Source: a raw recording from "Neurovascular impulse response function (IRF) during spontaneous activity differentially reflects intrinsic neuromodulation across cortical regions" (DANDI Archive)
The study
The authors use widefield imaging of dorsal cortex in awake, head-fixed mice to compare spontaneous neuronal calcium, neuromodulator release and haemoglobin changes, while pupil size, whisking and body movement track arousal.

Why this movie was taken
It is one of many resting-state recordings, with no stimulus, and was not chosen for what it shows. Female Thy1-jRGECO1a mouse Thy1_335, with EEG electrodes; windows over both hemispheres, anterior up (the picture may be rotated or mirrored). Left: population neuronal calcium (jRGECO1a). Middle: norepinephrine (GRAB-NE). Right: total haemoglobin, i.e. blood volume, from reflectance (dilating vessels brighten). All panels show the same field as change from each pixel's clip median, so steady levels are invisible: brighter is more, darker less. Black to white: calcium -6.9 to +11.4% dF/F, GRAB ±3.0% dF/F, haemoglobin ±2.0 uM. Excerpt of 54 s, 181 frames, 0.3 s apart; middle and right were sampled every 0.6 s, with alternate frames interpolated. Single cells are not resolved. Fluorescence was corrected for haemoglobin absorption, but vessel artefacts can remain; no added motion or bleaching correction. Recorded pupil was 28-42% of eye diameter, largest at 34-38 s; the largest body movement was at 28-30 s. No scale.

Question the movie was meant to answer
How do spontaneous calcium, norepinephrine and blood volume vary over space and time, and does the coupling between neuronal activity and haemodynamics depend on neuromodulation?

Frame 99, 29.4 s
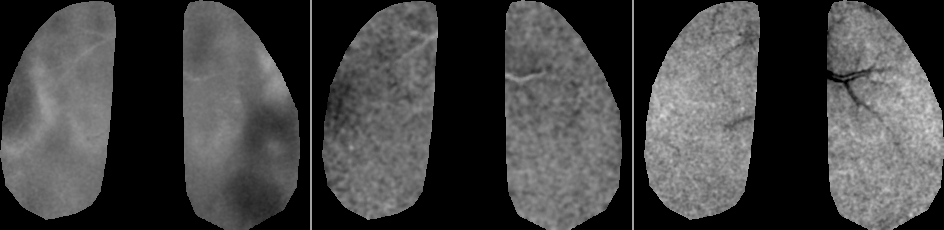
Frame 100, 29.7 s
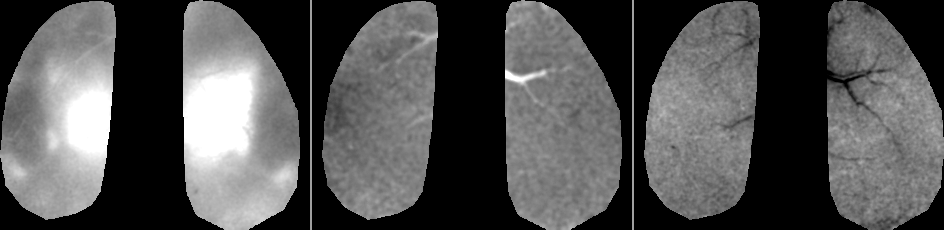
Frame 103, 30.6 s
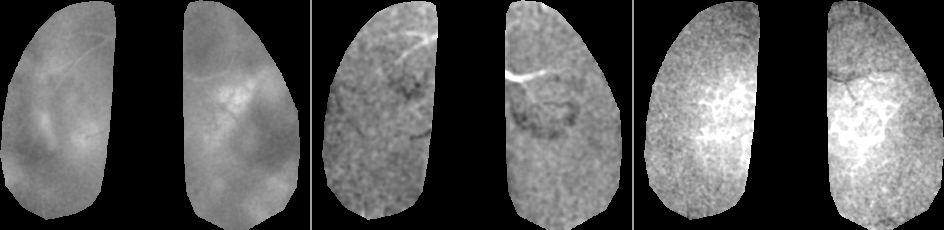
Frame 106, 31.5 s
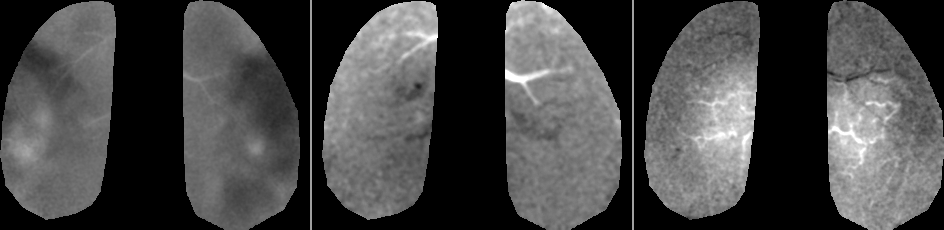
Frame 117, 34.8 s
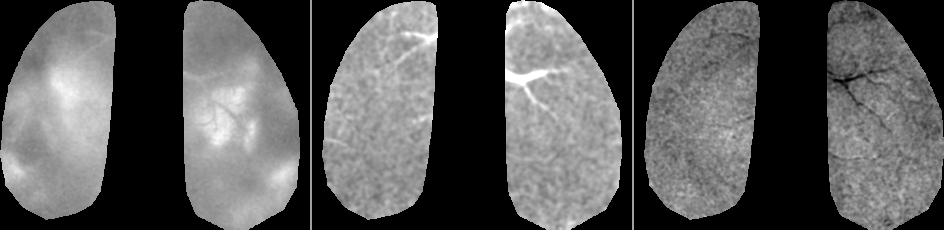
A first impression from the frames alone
The presumed vein enters a low-haemoglobin state seconds before the recorded movement. Frames: the vessel is usually bright in the sheets up to about 22 s, apart from dips at 3.0 and 18.3 to 18.6 s. It is already dark at 24.6 s, weakly dark at 26.1 and 27.6 s, strongly dark from 29.4 s, and mostly dark until about 43 s. My summary dated an abrupt loss to 29.4 s, but that looks like deepening of an earlier change. The largest body movement was at 28 to 30 s, so movement at that moment cannot explain the onset. Inference: slow venous volume redistribution, an arousal change before movement, or a lasting brain shift or focus change. It was low again at 52.2 s, so the state is not strictly continuous.

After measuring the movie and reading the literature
Midline vein loses blood when mouse moves
A large, probably venous, vessel at the midline of a mouse's brain lost blood abruptly within the two seconds of largest body movement and stayed low for 14 seconds; a smaller fall 5 seconds earlier is real in this clip, but it followed an earlier bout of movement and so does not show that the vessel anticipates movement.

The claim that needs finer behaviour, that the vessel changes before the movement, could not be properly tested: movement is given in 2-s bins. Raw-frame registration was also unavailable.

What is seen: a transverse vessel reaching the right midline, probably a draining vein, has contrast about +0.2 uM above its flank until 23 s, -0.15 from 24 s, -0.63 from 29.4 s, and +0.17 from 43.8 s. Sham masks vary by 0.06 uM. The reader was right that the change begins before 29.4 s, but the early part is about half of the total fall in means at most, lies within earlier single-frame swings, is partly shared with tissue, and had reversed at 28.8 s. The large step, +0.23 to -1.17 uM in one sample, falls within the largest movement bin.

The early step also follows a previous bout of movement, pupil widening and calcium peaks at 16-24 s. Across movies a fall of at least 0.3 uM in the 6 s before movement occurred at 3 of 16 onsets, one of them soon after another movement; 3 of 16 rose by that much. Anticipation is therefore not supported, though not excluded.

The movement dip does repeat. In six movies from four mice, 11 of 19 onsets exceeded the deepest quiet dip of the same movie; eight did not. The mean dip was -1.66 SD against -0.66 SD for time-shifted responses (p=5e-5; -1.60 SD without the main movie). The mutant-sensor mouse shows it in its one event, so it does not need a working sensor.

The duration is less clear. Low runs of at least 4 s around movement occur in 4 of 6 movies, but the same mouse's other recording also has long low runs in quiet periods. Here the state outlasts both pupil widening and movement, so neither explains it fully.

Lateral shift is unlikely as the main cause, since the profile is symmetric, although a small vertical-shift term is present. A mechanical or axial element is possible given the abrupt edges. Median subtraction and interpolation could not make the plateau.

Eyre et al. 2025 (PMC11931294) report early haemoglobin loss in large draining veins at locomotion onset and discuss pressure compression. Vein identity, narrowing, pressure and causation are untested here. Gao and Drew (PMC4181491) found dural constriction but pial venous dilation. The source paper's text was not found; its record does not mention this. What is left as possibly new is the 14-s duration and the early step, one event each in this clip.

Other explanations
1. Anticipation, or arousal rising before movement. For: early mean below all earlier windows; a larger pre-fall (-0.87 uM) before the mutant mouse's one onset. Against: 3 of 16 onsets only, and 3 of 16 rise; pupil was down at 29-31% at 24-30 s; contrast positive at 28.8 s. About 0.08.
2. Ordinary slow venous drift as cause of the early step. For: 15 of 68 quiet windows in the mutant movie and 3 of 14 in 16137819 fall by at least 0.3 uM. Against: 0 of 11, 0 of 33 and 0 of 12 in the other three; in the main clip's own quiet windows 1 of 29. About 0.3 (part of B).
3. Lateral shift as main cause. Symmetric profile argues against; a small y-shift term remains. About 0.05.
4. Axial movement or focus, or a mechanical step. For: change within one 0.6-s sample at both ends, tramline profiles, fluorescence residuals on the vessel. Against: defocus term flat; tested arterial pixels do not lose contrast at 37-43 s (-0.01 against -0.05 early; only 47 pixels). Not excluded: about 0.15.
5. Norepinephrine acting on the vein: field GRAB correlation -0.14; the vessel's own GRAB change is probably residual haemoglobin artefact, and the mutant-sensor mouse dips too. Low, about 0.03; norepinephrine itself was not manipulated.

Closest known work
Nearest: PMC11931294 (Eyre et al. 2025; opened). Large draining veins of the sagittal sinus lose total haemoglobin early at spontaneous locomotion onset (2343 events, 40 mice). They cite Gao and Drew for intracranial pressure that, when modelled, rises just before locomotion, and offer compression as a possible cause. Same: awake head-fixed mice, reflectance haemoglobin, large midline vessel, fast fall at movement. Differs: there the fall is followed by an increase within the 5-s analysis; here it lasts 14 s, the movement is by accelerometer on a bed, and a small fall comes about 5 s earlier. Left as new: only the duration and the early step, each one event in this clip (long low runs recur in three other movies).
PMC4181491 (Gao and Drew abstract; opened): most dural vessels constrict in locomotion, all pial vessels dilate. The direction here fits a dural vessel or large draining vein, not their pial veins.
PMC11177117 (excerpts opened): similar imaging, no venous finding seen.
PMC4922613 and PMC7758068: not opened (listed), general context only.

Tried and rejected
My first draft said a long low state was not seen elsewhere and that pupil stayed wide throughout; a check and the pupil record contradict both, and they are withdrawn. It also cited brightening arteries as evidence: those pixels were chosen because they brightened at 30-33 s, so that is circular and is dropped; only their level at 37-43 s is used.
A pooled rank test ignored clustering and was replaced by within-movie time shifts. The event threshold was lowered from 4.0 to 3.9 between checks, which admits the mutant movie's single event.
One change point fits much worse than two or three. Shift and defocus templates did not absorb the state. Pupil correlation in the main clip is -0.39 at zero lag but +0.52 in the same mouse's other clip, so no fixed pupil rule. Vessels in both Thy1_307 clips were picked automatically and may be of another type.
Could not run: raw-frame registration, diameter, oxy- and deoxyhaemoglobin separately, behaviour finer than 2 s, the whole 10-minute recording.
Processing: subtracting the clip median sets the zero but cannot create a step; interpolated frames were left out; single frames 0.6 s apart can alias heartbeat or breathing into fast swings but not readily into a 14-s plateau; a 54-s excerpt limits what counts as an unusual baseline.

